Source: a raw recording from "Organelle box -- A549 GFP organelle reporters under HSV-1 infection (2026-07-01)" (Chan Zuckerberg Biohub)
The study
Live A549 human lung adenocarcinoma cells, each well carrying one GFP-tagged organelle marker, are filmed uninfected or with mCherry-tagged herpes simplex virus 1 (HSV-1) at MOI 3 on a spinning-disk confocal.

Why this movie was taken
It is one of 16 fields from infected well B5, part of a survey of organelle markers; 9 uninfected fields with this marker come from well A5. It was not chosen for what it shows. Four panels of one field: top left, GFP-tagged G3BP1 (a stress granule marker), the archive's maximum projection, which may not span the cells' whole depth; top right, label-free phase reconstructed from brightfield, one plane; bottom left, the virus's mCherry, which fills infected cells, one plane; bottom right, Hoechst (DNA), one plane. Seven frames, at 0, 3, 6, 9, 12, 15 and 18 h after virus was added; 0.351 µm per pixel. Cells can move, divide or detach unseen between frames. Fluorescence is reduced in size and shown with gamma 0.7 and fixed contrast; the brightest parts can saturate. Bleaching, drift and focus are uncorrected. Fields of one well may overlap and are not independent replicates.

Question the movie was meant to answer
Do G3BP1 distribution, cell shape, viral mCherry and nuclear DNA staining change over 18 h after HSV-1 is added, and if so when and in which cells?

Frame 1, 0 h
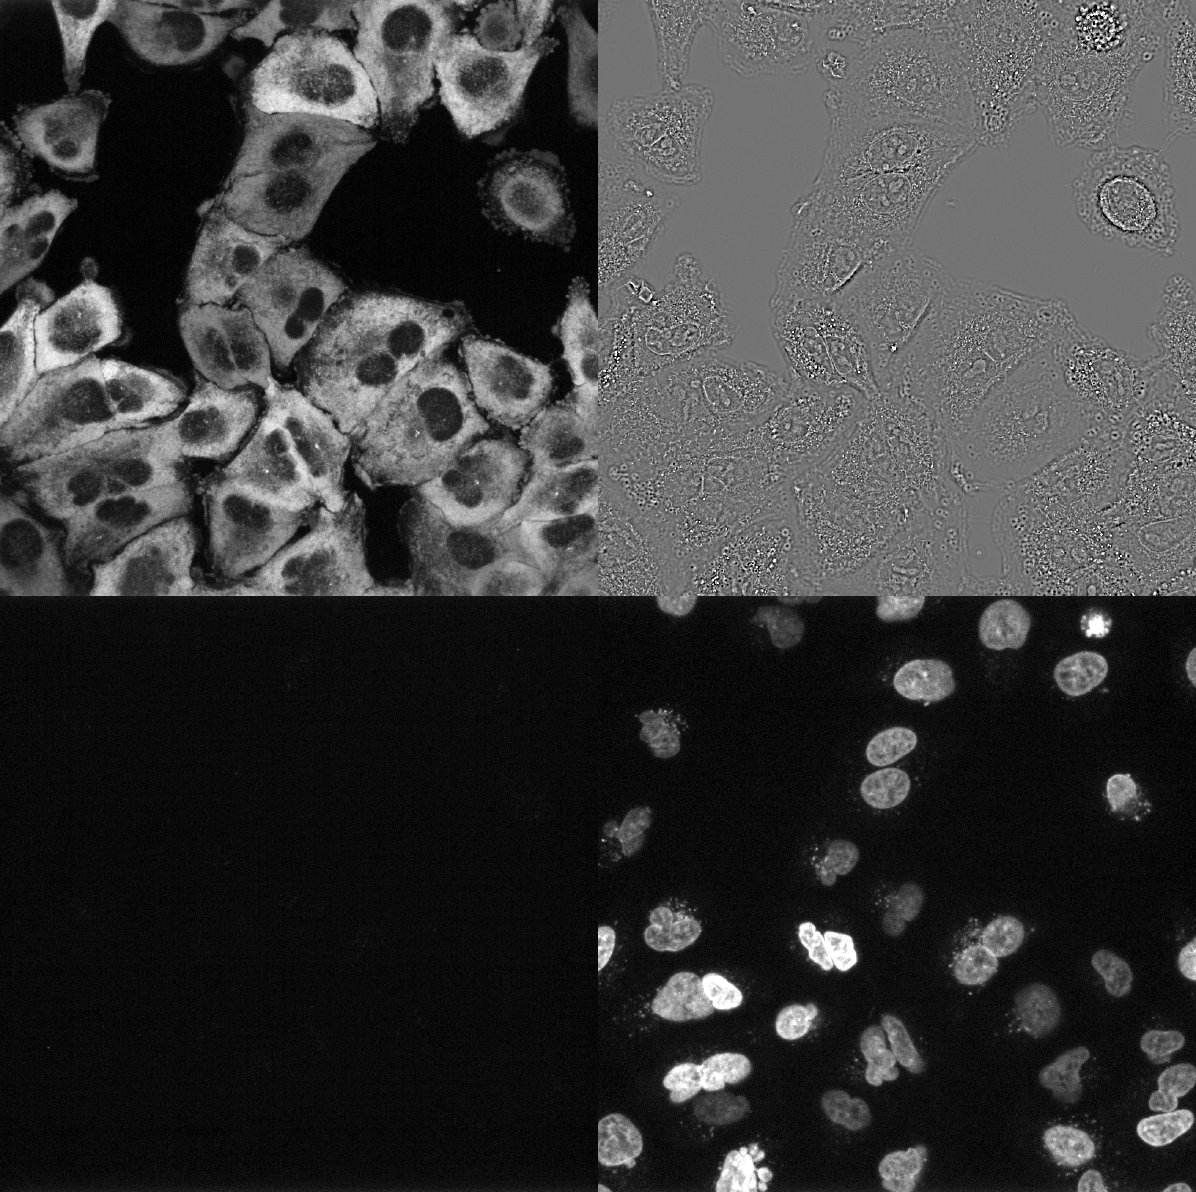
These A549 lung carcinoma cells are unstressed for the most part, and the virus is not yet expressing detectable protein. G3BP1 is an RNA-binding protein that normally stays dispersed in the cytosol. When translation initiation stalls, for example after the kinase PKR senses double-stranded RNA and phosphorylates eIF2α, G3BP1 condenses with untranslated mRNA into stress granules. Here it fills the cytoplasm and is largely excluded from nuclei, with only a few tiny puncta in scattered cells, so there is no widespread granule assembly. Differences in brightness between cells probably reflect reporter level and cell thickness.

HSV-1 delivers its DNA to the nucleus, where it transcribes and replicates. In other work, its Us11, ICP34.5 and vhs proteins restrain PKR signalling and granule formation, so the movie asks which side prevails. At MOI 3, random delivery predicts that about 95% of cells receive infectious virus, but mCherry is at background because expression takes hours.

The cells are spread and adherent, touching neighbours in patches around open gaps. Many nuclei are lobed or paired, with textured chromatin, so irregular nuclei precede any viral effect. One rounded, granular cell with intensely stained, fragmented DNA is probably already dying, independently of viral replication.

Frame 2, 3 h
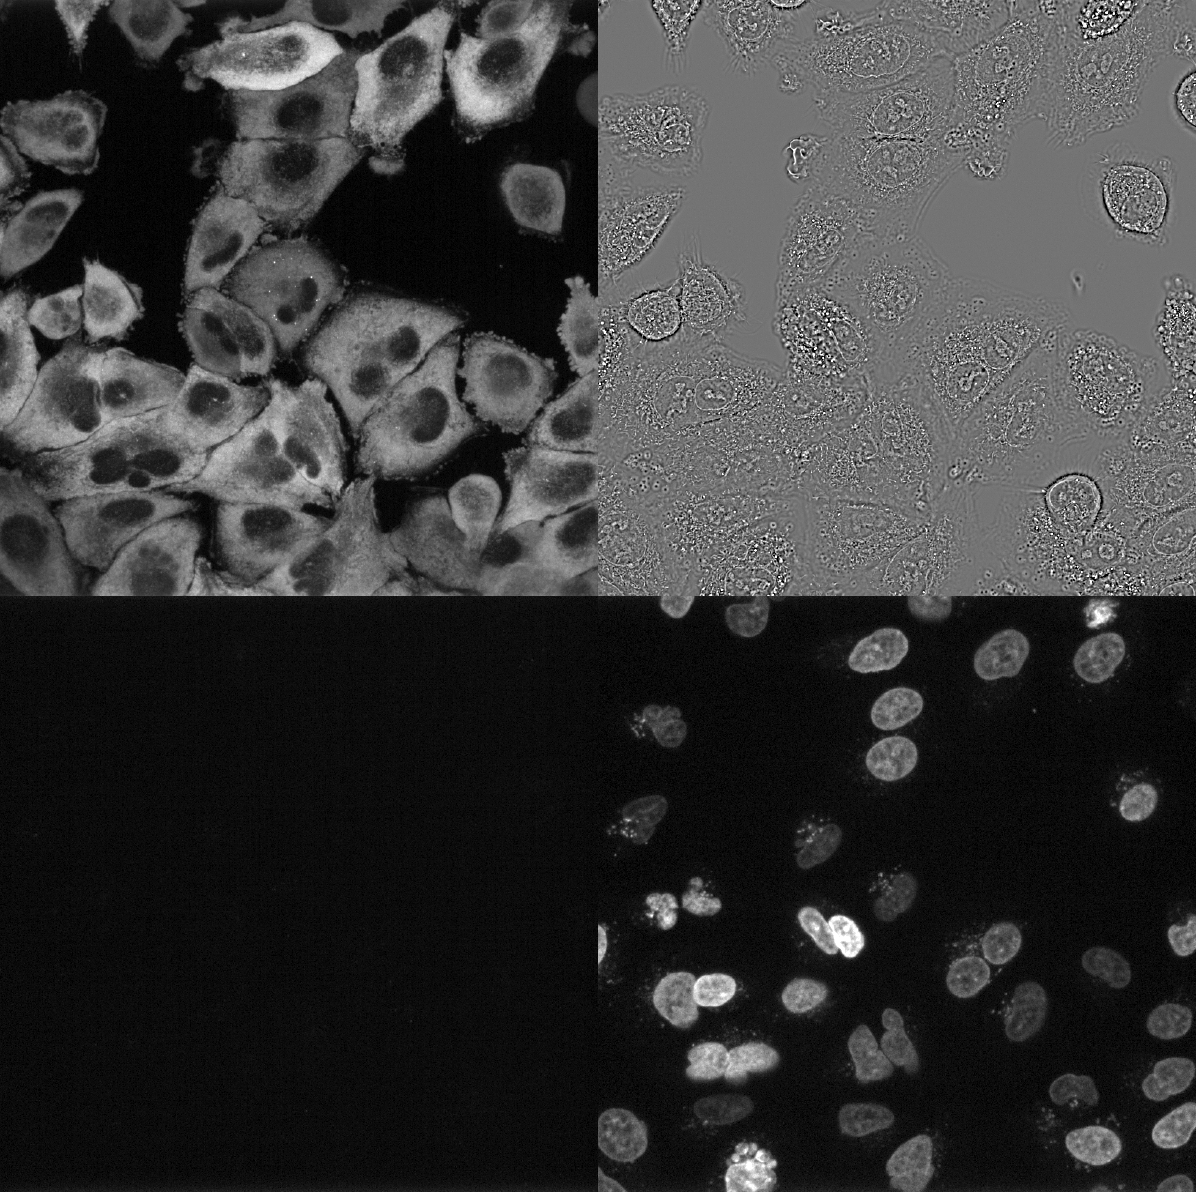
The infection is still silent in mCherry at 3 h, but the cells have begun to change. G3BP1 stays mostly dispersed and excluded from nuclei, yet its cytosolic signal has fallen by roughly a fifth. Uninfected fields of the same marker hold steady over these hours, so bleaching alone does not explain it. The fall may be an early sign of host shutoff, because in other work the RNase vhs arrives inside the virion and acts from the onset of infection [PMC4810271]. Silent mCherry may therefore be a lag before enough reporter accumulates, rather than absence of infection.

One spread cell near the centre now carries distinct cytoplasmic G3BP1 granules that it lacked at 0 h, so stress granule assembly starts in a rare cell before any detectable reporter.

Cell shape changes only locally. One cell on the left, with a single lobed nucleus at 0 h, is replaced by two small, adjacent cells, each with its own nucleus, so it probably divided between frames. The isolated cell by the large gap has drawn in its spread margin, and a rounded cell now sits among spread neighbours lower down; either could reflect ordinary shape change or early stress.

Many nuclei look smoother and several stain less brightly, but uninfected nuclei also lose some Hoechst signal. Chromatin is not visibly pushed to the nuclear rim, as it is in late HSV-1 replication.

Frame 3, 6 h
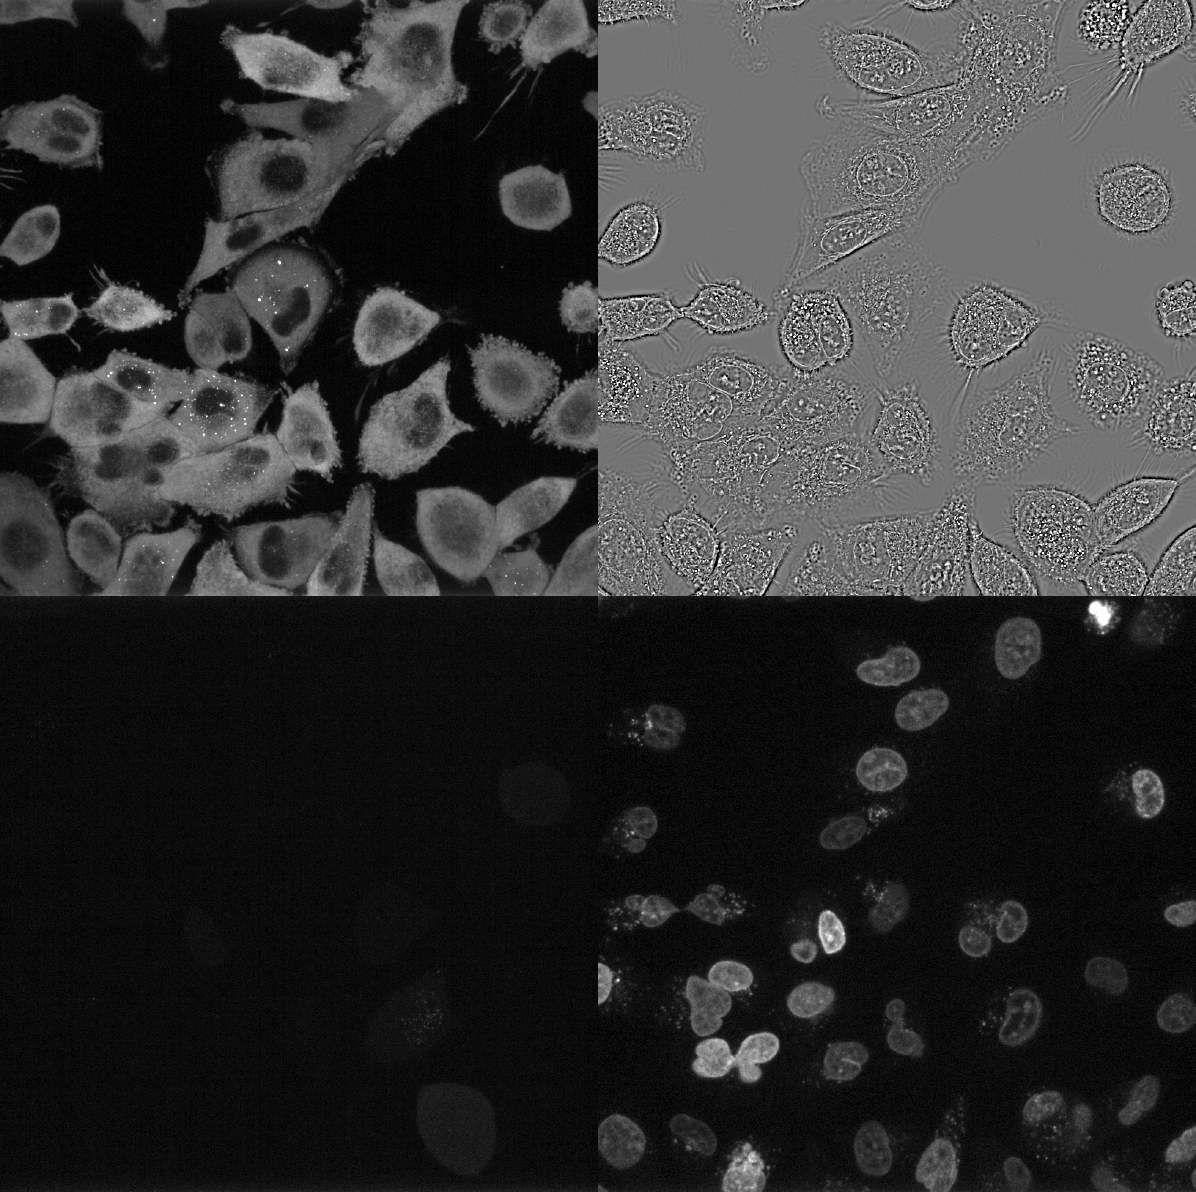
The infection becomes visible at 6 h: faint mCherry now fills a few cells, most clearly the isolated cell by the gap and a large rounded cell near the bottom. Many cells have drawn in, losing contacts and leaving thin retraction fibres, probably through cytoskeletal and adhesion changes. Uninfected cells at the same hour stay spread and cover more ground than at the start, so retraction belongs to the infected well. It extends beyond detectable mCherry, so it probably begins before reporter accumulates.

G3BP1 has condensed into bright cytoplasmic granules in a minority of cells: the central spread cell that already had them at 3 h, and several cells of the left-centre patch. Translation has probably stalled there, perhaps through PKR. Cells with clear mCherry keep G3BP1 diffuse, which fits viral suppression of granules, but positives are few and mCherry-negative cells may be infected too. G3BP1 has dimmed further overall, while uninfected fields stay nearly level, so bleaching alone is an unlikely cause and reduced host protein synthesis is possible.

A spread cell right of centre carries fine mCherry puncta clustered over its nucleus. Several nuclei in faintly mCherry-positive cells now have relatively brighter DNA rims, possibly early chromatin displacement by replication compartments. A thin bridge linking the two small cells on the left supports recent division.

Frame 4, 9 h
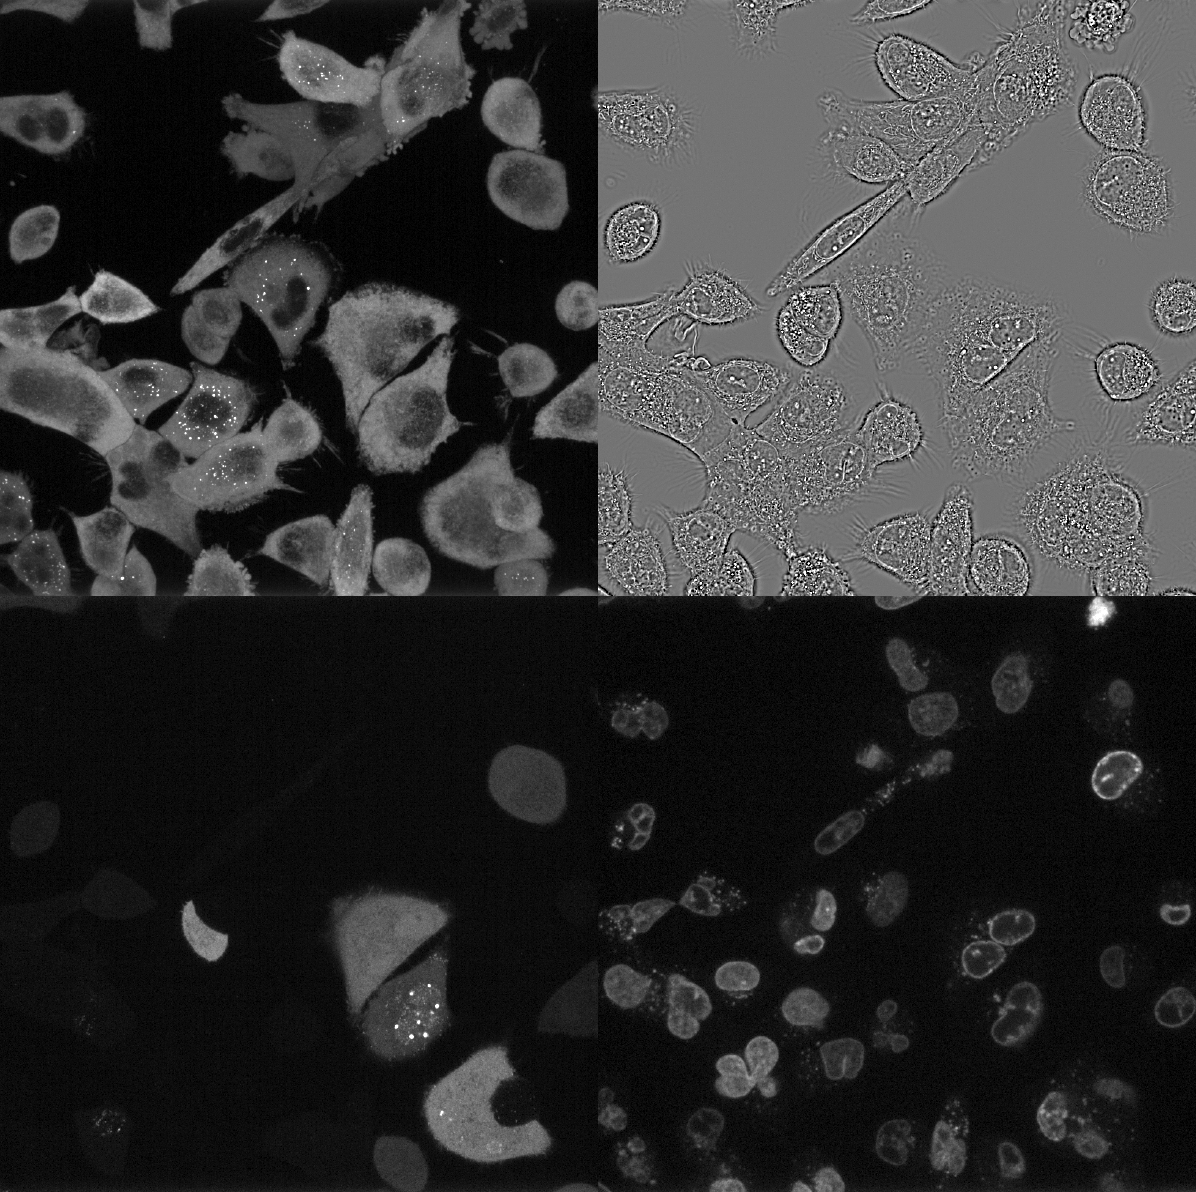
Viral gene expression is accelerating, but unevenly. mCherry now strongly fills the two abutting cells right of centre, the large cell below them and a crescent-shaped cell, and is weaker in the isolated cell by the gap and fainter in others. The crescent cell and the large lower cell each curve around a neighbour with little or no mCherry, either overlapping or partly engulfing it.

Stress granules also spread. They persist and look more numerous in the left-centre patch and now stand out in upper cells that had few, so translational arrest is probably sustained there. The brightest mCherry cells keep G3BP1 diffuse, strengthening the case for viral suppression. The granular cells have little or no mCherry; they could be uninfected, abortively infected or early in infection.

The mCherry puncta in the lower abutting cell lie within its nucleus, many against the displaced chromatin, and have no matching G3BP1 granules. They are probably nuclear clusters of the tagged viral product rather than cytoplasmic vesicles; tagged HSV-1 capsid protein VP26 can aggregate in nuclei in other work [PMC3432071], but the tag's partner here is not stated.

The isolated cell's nucleus has enlarged, its cross-section growing from about 160 to 230 µm², with DNA in a bright rim and clumps, consistent with viral replication compartments displacing chromatin. The upper abutting cell has respread, so retraction at 6 h was partly reversible.

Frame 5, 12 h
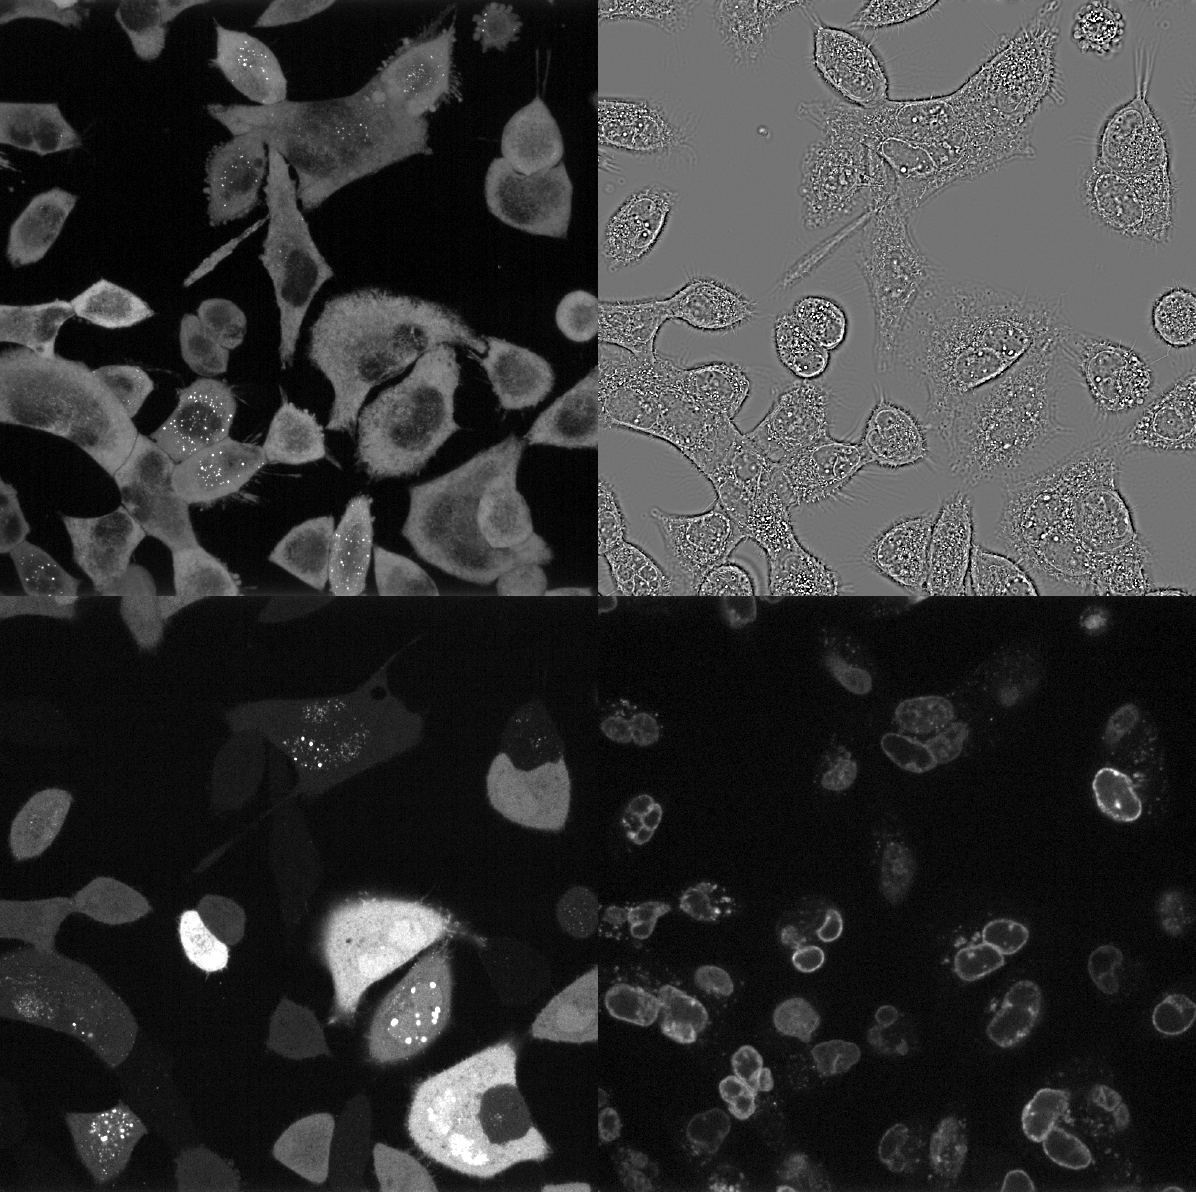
Viral expression is spreading through the field while the early cells still ramp up. The upper abutting cell, the crescent cell and the large lower cell have brightened sharply, while the large left cell and others have newly become positive or clearly brightened. Staggered onset within the first round is likely, although secondary spread is possible by now.

Stress granules are already dissolving in some cells. The central spread cell, granular since 3 h, has probably narrowed into the central spindle cell, which has lost most of its bright granules just as faint mCherry appears. One upper member of the left-centre patch has lost its bright granules too, still without clear mCherry. Granules persist in the mCherry-negative left-centre pair and have grown in a nearly negative spindle cell at the bottom. Small granules coexist with faint mCherry in the upper patch, so granule loss tracks the onset of expression only loosely.

More nuclei, including the crescent cell's, now show DNA confined to a bright rim, consistent with advancing replication.

Three nuclei that lay well apart at 9 h, in the elongated mCherry-positive cell and cells beside it, now cluster in one upper sheet with continuous mCherry and no visible G3BP1 border. The cells have probably fused, although tight overlap could look similar. Its brightest mCherry puncta lie over these nuclei.

The crescent cell and its neighbour now sit side by side, making the engulfment suggested at 9 h less likely for that pair.

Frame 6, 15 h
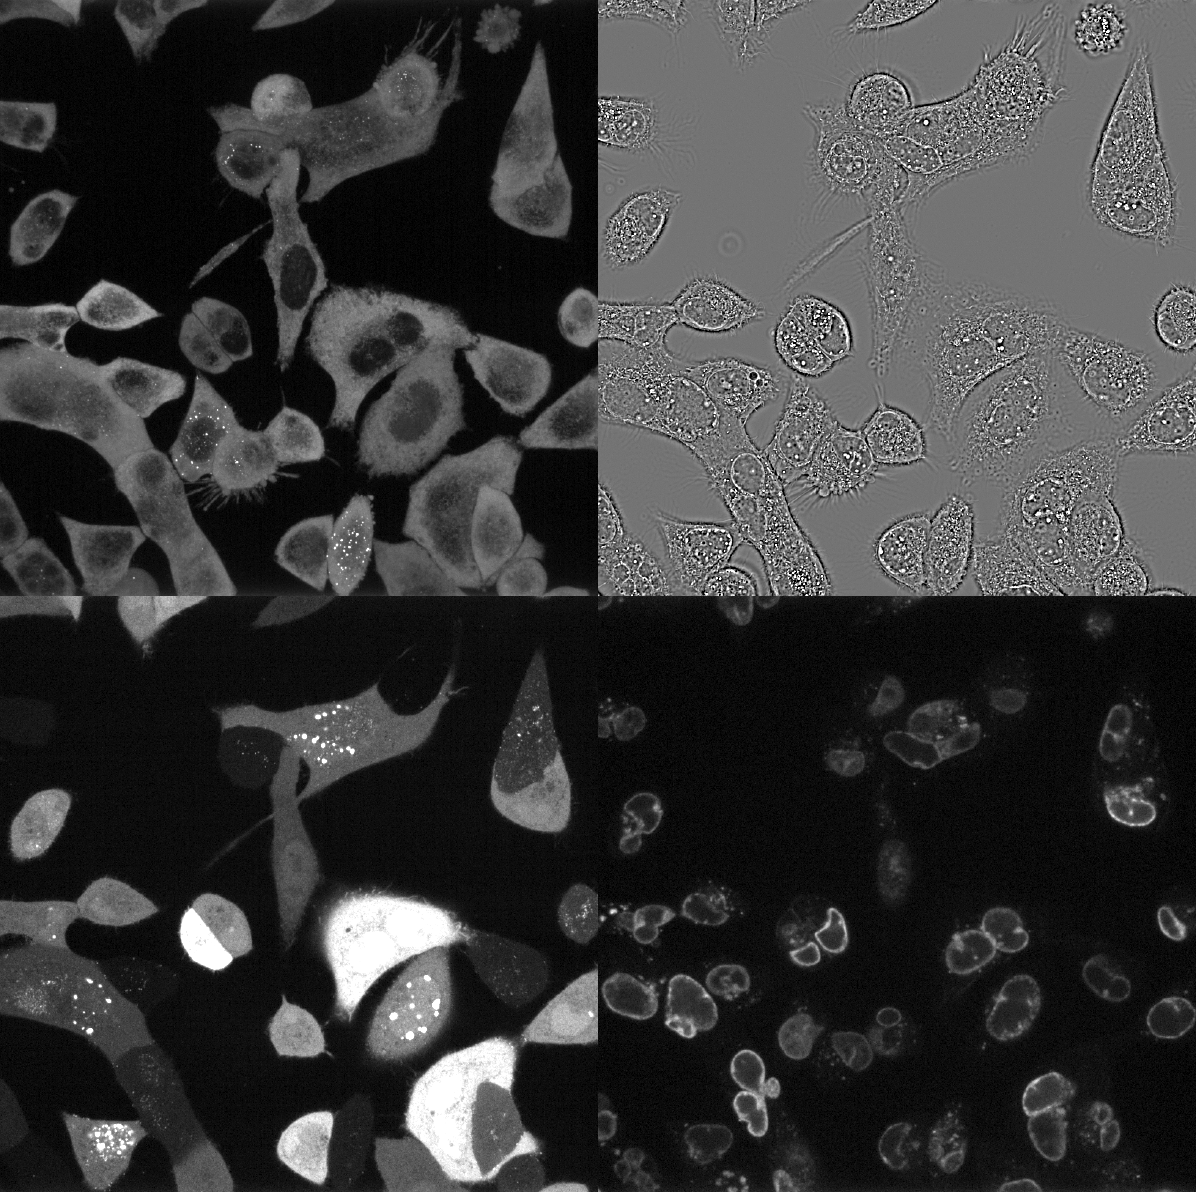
Infection has become nearly field-wide by 15 h. The crescent cell's neighbour, the central spindle cell, the small spiky cell and the upper sheet have gained mCherry three- to sixfold, while the brightest cells exceed the display range. The lower abutting cell and the cell paired beneath the elongated upper-right cell rise by only about a third, so their reporter output is probably slowing. The fast-rising cells could be late starters or secondarily infected.

Granule-bearing cells are now fewer. The upper oval cell has rounded and lost nearly all visible granules. In the left-centre pair, one cell has lost most of its own as it contracts, while the other keeps a reduced set. These cells still lack clear mCherry, so falling granules cannot be credited simply to high viral expression. Renewed translation or early viral suppression are possible. The upper left-centre cell, cleared of bright granules by 12 h, now turns faintly mCherry-positive, which favours suppression early in infection. The bottom spindle cell keeps its granules, with little mCherry.

The large mCherry puncta in the upper sheet and large left cell lie mostly within nuclei, often beside the DNA rim, and have no matching G3BP1 granules. They are probably nuclear clusters of viral product rather than lysosomes. DNA rims persist, and the crescent neighbour's nucleus now has a bright, indented one, consistent with advancing replication.

